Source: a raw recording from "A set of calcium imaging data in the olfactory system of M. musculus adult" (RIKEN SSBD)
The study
In vivo two-photon GCaMP imaging at several stages of the adult mouse olfactory system, comparing activity during nasal airflow (natural breathing, artificial sniffing or continuous flow) and during odors at several dilutions.

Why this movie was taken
It is one trial of many, from a series pairing continuous with periodic airflow; this one is labelled continuous. It shows olfactory bulb mitral/tufted cells, inferred to be their dendrites in glomeruli, in a living mouse. GCaMP (variant not recorded) brightens when calcium rises. Odor (octylamine 1:100) and airflow are inferred from file labels; the odor itself may be pulsed. Both panels show the same 509 x 24 µm strip, 0.66 µm per pixel. Top: gray fluorescence, fixed contrast, lightly smoothed. Bottom: dF/F against the mean of 47-52 s, blurred by 4 µm; black no change, red +30%, yellow +80%, white +150% or more, blue -25%, cyan -50%. There are 207 frames, 0.106 s apart, each the mean of 3 scans, excerpted from 47.0 to 68.8 s of a 76 s recording. Odor times are not recorded; onset near 54 s is only inferred from sampled trials of the series. Motion, bleaching and detector offset are not corrected; fast events are averaged. The trial was not chosen for its content and may be uneventful.

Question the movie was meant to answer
Does calcium signal along the strip change around odor presentation under continuous airflow and, if so, where, when and in which direction?

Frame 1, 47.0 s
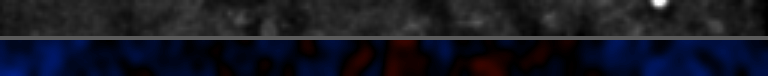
Mitral and tufted cells, the output neurons of the olfactory bulb, probably contribute the dendrites in this strip. In the mouse bulb generally, each sends one apical dendrite into a single glomerulus, where axons of sensory neurons sharing one odorant receptor excite it with glutamate, while periglomerular and granule interneurons restrain it with GABA. Calcium enters these dendrites as they depolarise and spike, so GCaMP brightness follows their activity with a lag; a fall below baseline would suggest that ongoing firing has been suppressed. Sensory neurons also respond to air pressure, so breathing normally imposes a rhythm on the bulb. Continuous flow should weaken that rhythm, and the trial asks how the output cells then handle octylamine, an amine.

The tissue now appears to be at rest, before the inferred odor onset. GCaMP is dim and patchy, as expected of a mesh of fine processes, with one compact, very bright body near one end that may be a strongly expressing or calcium-loaded cell. Calcium signal sits slightly above its baseline mean in a few mid-strip patches and slightly below it toward both ends. These small differences may be spontaneous activity, but noise or slight brain motion could produce them too, and no glomerulus-sized territory is clearly active.

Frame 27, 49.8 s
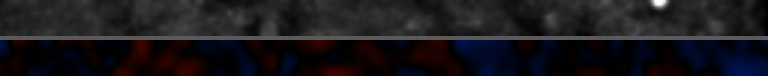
The mitral and tufted cell dendrites remain at rest, with no sustained calcium rise or fall in any part of the strip. The mid-strip patches noted at 47.0 s have gone by 47.4 s. Since then, stretches of dendrite up to about 110 µm long have flickered by 5-10%. Mid-strip dips near 47.8 and again near 48.8 s, dendrites around the bright body rise together at 48.2 s beside a dipping stretch nearer mid-strip, and a group toward the far end rises at 49.4 s. None holds its sign for more than a few tenths of a second, which argues against a steadily active or suppressed glomerulus.

Dendrites within one stretch rise and fall together, but only weakly with those further along the strip. Photon noise would not group them this way and a focus shift should move neighbours alike, so much of the flicker is probably weak spontaneous firing, each glomerulus following its own input. It shows no regular cycle, so continuous flow seems to have removed any strong breathing rhythm. This flicker sets the bar: a convincing odor response should be larger, last longer and stay in one territory.

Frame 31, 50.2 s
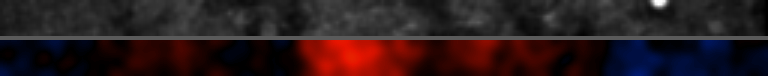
A group of mitral and tufted cell dendrites about 80 µm across has become active together in mid-strip, the first change to clear the earlier flicker. Its calcium signal begins rising near 50.0 s and reaches about 30% or slightly more above baseline by 50.2 s. The size and the abrupt edge on one side fit a single glomerulus, whose dendrites share sensory input and excite one another, so a shared burst of glutamate could depolarise them together. The neighbouring stretch, toward the bright body, rises more weakly, perhaps as a second glomerulus or through out-of-focus signal.

This precedes the inferred odor onset by almost 4 s, so it is probably spontaneous or airflow-driven, unless the odor came earlier than inferred. Brain movement is a less likely cause, because the bright body and fine processes stay in place. The slight dip around the bright body remains within earlier flicker and does not establish inhibition.

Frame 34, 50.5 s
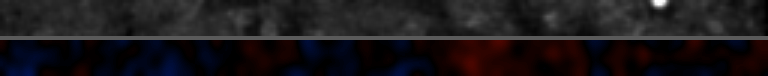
The mid-strip dendrites have ended their shared burst. Their calcium signal falls from about 30% above baseline at 50.2 s to roughly 10% at 50.4 s and baseline by 50.5 s, so the whole event lasted only about half a second. Sensory drive probably stopped and the cells fell silent, letting pumps and exchangers clear the calcium. GABA from periglomerular cells may have helped cut the burst short, but the dendrites show no dip beyond flicker that would indicate suppression. A fall this quick is also compatible with a brief focus shift, although fine structures hold their places.

The neighbouring stretch follows a different course: it holds or rises slightly at 50.3 s and is still weakly above baseline at 50.5 s. This lag favours a second glomerulus with its own input over out-of-focus spill from the first. The dip around the bright body has gone, as expected of flicker. Such a short event looks more like a spontaneous or airflow-driven burst than a sustained odor response.

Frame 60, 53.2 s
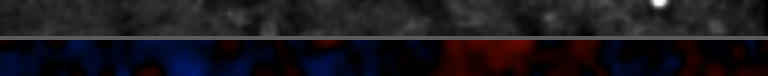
Small groups of mitral and tufted dendrites become weakly active in different combinations before the inferred odor onset. The stretch beside the 50.2 s burst, toward the bright body, is still raised by 5-10% at 50.9 s with a sharp border, then flickers out by 51.5 s. By then, dendrites at the end of the strip farthest from the bright body have risen together over about 85 µm. They reach about 10% above baseline, hold most of it through 51.9 s and fade by 52.8 s. At 53.0 s the mid-strip dendrites and the stretch beside them rise together by about 8%; by 53.2 s mid-strip is quiet while the neighbour stays up behind the same border, which strengthens the case for a separate glomerulus.

This pattern suggests each glomerulus receives its own fluctuating drive, probably spontaneous, with neighbours sometimes sharing an event. No regular interval separates the rises, so a strong breathing or airflow rhythm is unlikely. They are weaker than the 50.2 s burst, and slight focus drift could contribute. The shallow dip now at the far end does not establish GABA inhibition: the baseline average includes part of that end's own rise, so quiet dendrites may read slightly negative.

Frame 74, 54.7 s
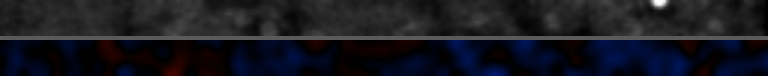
The mitral and tufted dendrites keep bursting weakly in separate groups, with no lasting response just after the inferred odor onset. The stretch beside the mid-strip territory fades by 53.5 s, as dendrites between the far end and mid-strip rise by about 5%. By 54.0 s that rise has gone and the first stretch is up again, by about 10-15% at its centre. At 54.2 s it is quiet and the neighbouring mid-strip dendrites are up instead, by about 10% over some 80 µm; they drop slightly below baseline by 54.5 s.

This swap across one border supports two glomeruli with separate input, although the same two groups rose together at 53.0 s, so they do not strictly alternate. GABA interneurons might briefly set neighbours apart, but differently timed sensory drive would do the same. The strip is nearly quiet at 54.7 s, and its shallow dips stay within flicker, so neither odor excitation nor inhibition is established.

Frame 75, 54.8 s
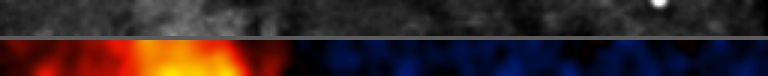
Mitral and tufted dendrites between the far end and mid-strip have fired strongly together, giving the first candidate odor response. Within about 0.1 s, calcium signal across some 75 µm jumps from near baseline to roughly 40-75% above it, well over twice the 50.2 s burst, and the raw GCaMP brightens to match. The size fits one glomerulus, probably the territory that rose weakly at 53.5 s. Such a fast, shared rise suggests a synchronous volley of glutamate from sensory axons, amplified by excitation between the dendrites.

The far-end dendrites rise too, mostly by about 10-20%, perhaps as a second, less strongly driven glomerulus or through out-of-focus signal. The bright body stays in place, so movement is an unlikely cause. Timing, just under 1 s after the inferred onset, suits octylamine, but only persistence would separate it from another burst. The mid-strip glomeruli do not join in; their shallow dip stays within flicker, so lateral inhibition is unproven.

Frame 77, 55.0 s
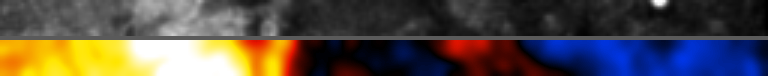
The far-side mitral and tufted dendrites are now strongly excited, while those around the bright body lose calcium signal. In the territory that fired at 54.8 s, the signal averages about 130% above baseline by 54.9 s and reaches at least 150% in its core at 55.0 s, where the display saturates. The far-end dendrites follow about 0.1-0.2 s later, reaching 60-90%. Their separate time course favours a second, later or less strongly driven glomerulus over pure out-of-focus spill. The stretch beside mid-strip, toward the bright body, begins to join weakly at 55.0 s.

This is far beyond the earlier bursts and makes an octylamine response likely, though persistence is still untested. Over roughly 150 µm around the bright body and beside it, the signal sinks in step to about 15-20% below baseline, exceeding earlier flicker, just as the first territory peaks. Odor-recruited GABA interneurons could be silencing tonic firing there. A small focus shift remains possible, but a repeat trial with the same odor and airflow shows a similar dip around the bright body at the same stage, and processes there keep their places, so suppression is the better reading.

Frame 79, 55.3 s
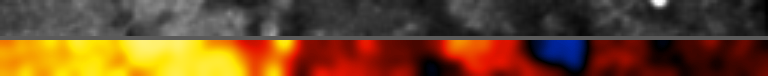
The odor-like response spreads to more mitral and tufted dendrites as its strongest glomerulus passes its peak. Calcium signal there falls from about 140% to roughly 70-110% above baseline, suggesting that firing has slowed, through weaker sensory drive or GABA feedback. The far-end dendrites peak near 55.1-55.2 s at about 90% and are still at 60-85%, so their different course further supports a separate glomerulus. The stretch beside mid-strip, toward the bright body, climbs to 30-50% over about 40 µm, and by 55.3 s the mid-strip dendrites are up by 15-30%.

Around the bright body, the broad dip shrinks at 55.1-55.2 s and turns to about 10% above baseline by 55.3 s. A loss and gain within 0.3 s could be early GABA inhibition followed by delayed excitation or rebound; a focus shift fits less well, because other territories change on different schedules. Only a patch about 25-30 µm wide, between the active stretch and the bright body, stays about 15% below baseline, making it the better candidate for local suppression.

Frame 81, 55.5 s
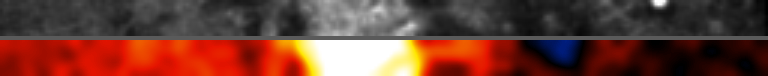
A second strong response has now begun in mid-strip, as mitral and tufted dendrites that were up only 15-30% at 55.3 s fire together. Across about 80 µm, probably the territory that burst at 50.2 s, calcium signal averages roughly 80% above baseline by 55.4 s and reaches 150% or more in its core by 55.5 s. This comes about 0.5 s after the first glomerulus fired. The sharp borders and brightening of processes already in view favour a glomerulus with its own late input, perhaps from sensory neurons with a less sensitive receptor.

Meanwhile, the first glomerulus falls to about 30-45% and the far-end dendrites to 20-30%, so their drive has waned for now. Their decline began before this surge, so inhibition from the new glomerulus did not start it, though GABA could hasten it. A rise and fall this brisk fits a single pulse of octylamine drive better than steady excitation. The patch suspected of suppression still sits about 10% below baseline.

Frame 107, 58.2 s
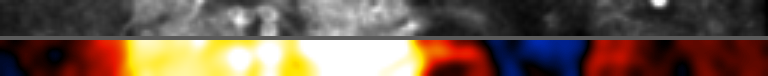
The odor-like response has become rhythmic: mitral and tufted dendrites across much of the strip now pulse about every 0.6 s. In the first glomerulus, calcium peaks near 55.7, 56.3, 57.0, 57.5 and 58.1 s at about 130-140% above baseline and falls to 45-60% in between, as if waves of sensory glutamate keep arriving. No such rhythm preceded the response, so octylamine itself probably comes in pulses; 0.6 s is the artificial sniff interval of the companion trials. The mid-strip core sits at the 150% display ceiling, but its raw GCaMP also pulses, with slowly shrinking peaks. Two compact bodies about 12 µm wide pulse in step with the first glomerulus and fall only to 75-120%. They may be tufted or periglomerular somata, since responsive cells usually lie within 20 µm of their glomerulus (PMC3578271).

The dendrites around the bright body swing from about 10% below to 10-15% above baseline, some 0.15 s behind the first glomerulus. The patch below baseline sinks to about 15% as that glomerulus peaks and nearly recovers between peaks. Such different phases argue against focus shifts and fit lateral GABA inhibition, or separately timed input. The far-end dendrites return near baseline by 56.0 s, with only a faint ripple.

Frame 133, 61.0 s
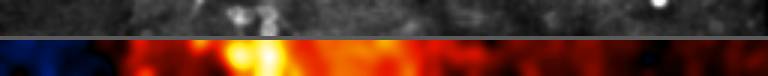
The pulsed response continues, but the glomeruli now part ways. The first glomerulus keeps pulsing about every 0.6 s, with peaks near 58.8, 59.3, 59.9 and 60.6 s at 115-130% above baseline and troughs near 40-45%. The mid-strip mitral and tufted dendrites instead lose calcium in steps, from about 145% at 58.2 s to 75-80% at 60.0 s and 45% at 61.0 s. Odor drive evidently still arrives, so the mid-strip decline probably reflects adaptation of its own sensory neurons, as found after prolonged odor in other work (PMC4585128), or local GABA inhibition. By 61.0 s the first glomerulus is at 20%, below every earlier trough, which suggests the pulses are ending. The two compact bodies remain strongly active.

Dendrites around the bright body respond more to each pulse, with peaks of about 25, 30, 32 and 43% from 58.9 to 60.7 s, each about 0.15 s after the first glomerulus. Repeated odor may be recruiting them, or their inhibition may be fading. The suppressed patch still sinks by about 10% when the first glomerulus peaks and returns to baseline between peaks, then rises above it by 61.0 s. That opposition fits lateral inhibition released as the drive stops, and focus shifts would not easily produce it.

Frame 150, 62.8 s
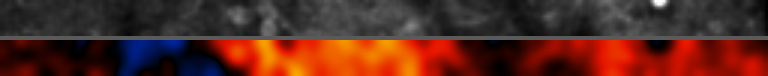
The 0.6 s rhythm has stopped, and the first glomerulus falls silent while mid-strip mitral and tufted dendrites become active again. The last pulse peaked at 60.6 s and none follows near 61.2 s, so octylamine drive has probably ended. In the first glomerulus, calcium drops from about 20% above baseline at 61.0 s to below it by 61.2 s, averages nearly 20% below at 61.6-61.8 s, about 25% in its core, and nears baseline by 62.8 s. GABA inhibition or after-hyperpolarisation may be suppressing tonic firing there; a repeat trial shows the same undershoot. The two compact bodies decay more smoothly, from above 100% to about 35-55%, as firing slows or calcium clears.

Mid-strip signal dips to about 25-30% at 61.3 s, then rebounds without any rhythm to 60-75% by 62.5 s before easing. Adaptation alone does not explain this: residual odor, or release from inhibition, may drive it. Dendrites around the bright body also dip at 61.3 s, to about 7% below, then climb steadily to about 20% by 62.8 s. Such different time courses are not easily made by a focus shift.

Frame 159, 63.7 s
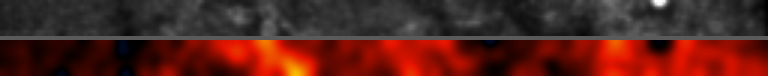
Drive to the mid-strip glomerulus now wanes, and its mitral and tufted dendrites lose calcium. Across the core, the signal slides without another burst from about 45% above baseline at 62.8 s to 30% at 63.1 s and 15-20% at 63.7 s. This is slower than the same dendrites cleared their 50.2 s burst, in about 0.3 s, so pumping and GCaMP's own decay do not set the pace; firing is probably tapering off.

The two compact bodies stay near 30-50% and a slender oblique process beside one of them near 55-65%, so they follow their own course. These bodies shed tens of percent between odor pulses within 0.3 s, so such a lasting level suggests weak continued firing more than slow clearance, though slow focus drift could add to it.

The first glomerulus stays just below baseline until 63.3 s, by a few percent in most of it and nearly 10% at its far-end edge, then rises about 10% above by 63.7 s. Fading after-inhibition or resumed tonic firing would fit. Dendrites around the bright body hold near 20-35%, suggesting separate, lasting drive.

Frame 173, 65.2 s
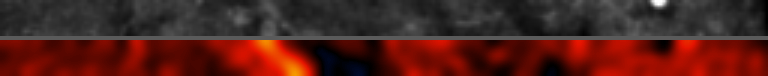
The strip has settled into a weak, uneven afterglow, with no new glomerular burst and no rhythm. Mid-strip mitral and tufted dendrites stay within about 25% of baseline, and after a brief flicker at 64.2 s part of the core has sunk to baseline by 65.2 s. That fits strong odor drive having ended, and does not show inhibition.

The oblique process hardly decays, holding near 55-65%, and the compact bodies beside it remain raised. Such a plateau suggests continued firing, but a lasting small shift that brings a thin neurite into better focus is also possible.

The far-end and first-glomerulus dendrites drift up together from about 5-10% to about 15% by 64.7 s and roughly hold there. Tonic firing may be returning after suppression, though their shared, shallow rise lacks the territorial timing of the odor responses, so focus drift is equally plausible. Dendrites around the bright body remain about 20-25% up.

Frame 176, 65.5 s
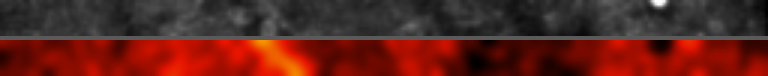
The first glomerulus's mitral and tufted dendrites become slightly more active together, almost 5 s after their strong drive ended. Their calcium signal rises from about 14% above baseline at 65.3 s to about 20% at 65.4 s and 25% at 65.5 s, across most of the territory. At 65.4 s the rise stops at the far-end border, with the far-end dendrites near 10%, but by 65.5 s they too reach about 15%. Mid-strip dendrites step up at the same moment, from near 5% to about 15%, so this is not an event of one glomerulus alone. Weak spontaneous firing shared by several glomeruli could do this, as could a small focus shift. The step is about as large as the pre-odor bursts, so airflow or ongoing activity could explain it without odor, and it still has to outlast flicker.

Dendrites around the bright body do not join in and stay near 20%, and the stretch between them and mid-strip holds near 10%, so the whole strip does not move as one. The oblique process holds near 55-60%, still without clear decay.

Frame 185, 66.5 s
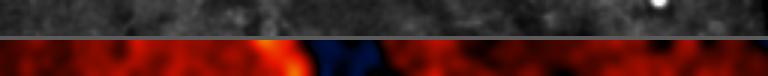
Part of the mid-strip glomerulus now settles back to its resting calcium level while its surroundings stay raised. Over about 50 µm beside the oblique process, the mitral and tufted dendrites slide from about 15% above baseline at 65.5 s to near baseline by 65.8 s and about 3-5% below it by 66.5 s. The dip is no larger than the flicker before the odor, so suppression is not established, although its sharp borders last for over half a second. With odor drive probably over, GABA or after-hyperpolarisation may be holding tonic firing down there, and in a repeat trial the same territory sinks somewhat further. The rest of mid-strip stays about 10% up, so the difference is local; a small focus shift out of one dendritic tuft remains possible.

The first glomerulus holds about 25% until 65.8 s, then roughly 20% through 66.5 s, so its activity continues at a low level. Dendrites around the bright body fall from about 20% to about 13% only at 66.5 s, still within flicker. The oblique process is near 50%.

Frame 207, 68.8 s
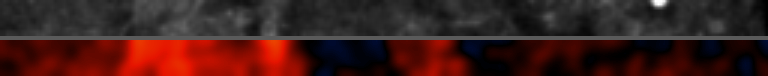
The first glomerulus remains weakly active and is slowly gaining. Its mitral and tufted dendrites rise from about 20% above baseline at 66.5 s to 28% by 66.9 s and hold near 25-35% through 68.8 s. The border with the far-end dendrites, at 10-20%, stays sharp. The signal has climbed gradually since it left its undershoot near 63.5 s, so this looks more like slowly recovering tonic firing than a new burst. Rebound after suppression, airflow or residual odor could support it; slow drift of the whole strip may add a little.

The quiet mid-strip patch rises a few percent above baseline at 67.1-67.6 s, then returns to about 4% below by 68.4 s, within flicker. The first glomerulus stays active throughout, so its activity alone does not set this level; local GABA or small focus shifts could.

The oblique process finally fades to about 40%, fitting waning firing or slow clearance. Dendrites around the bright body, still near 15-18% at 67.2 s, sink almost to baseline. The strip ends near rest, but not fully reset.

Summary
Mitral and tufted cell dendrites work here in glomerulus-sized groups, each probably driven by glutamate from its own sensory axons and restrained by GABA interneurons. GCaMP follows their firing with a lag. From 47.0 to 54.7 s the groups only flickered, each largely on its own, with brief bursts, the clearest at 50.2 s. At 54.8 s one territory fired strongly, and the far-end dendrites followed briefly at 60-90%. The mid-strip territory joined about 0.5 s later and stayed at the 150% display ceiling until about 58.5 s, with slowly shrinking pulses hidden beneath it. From 54.8 to 60.7 s the response was a train of about ten pulses 0.6 s apart: the first territory swung between about 45 and 130%, dendrites around the bright body followed some 0.15 s later, and a patch beside them fell as the first territory peaked. When the pulses stopped, the first territory sank nearly 20% below baseline (61.6-61.8 s), mid-strip rebounded at 62.5 s before decaying, and dendrites around the bright body stayed raised near 20% for several seconds. By 68.8 s the first territory was weakly active, at 25-35%, and most of the rest was near baseline.

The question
Yes, with the caution that odor times are not recorded. The main direction is up: in the first territory from 54.8 s, at the far end by 55.0 s and in mid-strip by 55.4 s, all far above the earlier flicker (compare 53.2 with 55.5 s). Decreases are smaller: a patch between mid-strip and the bright body (55.0-60.6 s, about 15% at its lowest in most pulses), the dendrites around the bright body between pulses, and the first territory after the train. A repeat trial with the same odor and airflow shows the same order, pulses, patch and undershoot, so octylamine is the likely cause, although no blank trial was available. Under continuous airflow there is no 0.6 s rhythm before or after the train, whereas the periodic-airflow trials show it throughout. Continuous flow therefore removes the airflow rhythm, and the pulses here probably reflect pulsed odor. The separate phases make focus shifts an unlikely explanation, but GABA inhibition is inferred, not shown.

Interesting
1. Territories answer the same pulses at different phases: the first leads, the dendrites around the bright body lag by about 0.15 s and the suppressed patch is nearly opposite. This could mean receptors of different sensitivity, or lateral inhibition. I am confident of the timing, not its cause. Sensory axons imaged alongside, with odor valve times recorded, would separate these.

2. With repeated pulses mid-strip weakens while the dendrites around the bright body grow, from about 10 to 43%, as the first territory stays nearly constant. Adaptation of one set of sensory neurons and fading inhibition of another glomerulus would fit. I am confident of the trends. Varying pulse number and dilution, with GABA receptor block, would test this.

3. After the pulses, the first territory falls below baseline and then climbs slowly to 25-35%, while mid-strip rebounds at once. Two compact bodies beside the first territory pulse with it and then stay raised for seconds; they may be tufted or periglomerular cells. I am confident of the undershoot, less of the later climb, which slow drift could exaggerate, and least of the cells' identity. A structural reference dye and cell-type labelling would help.

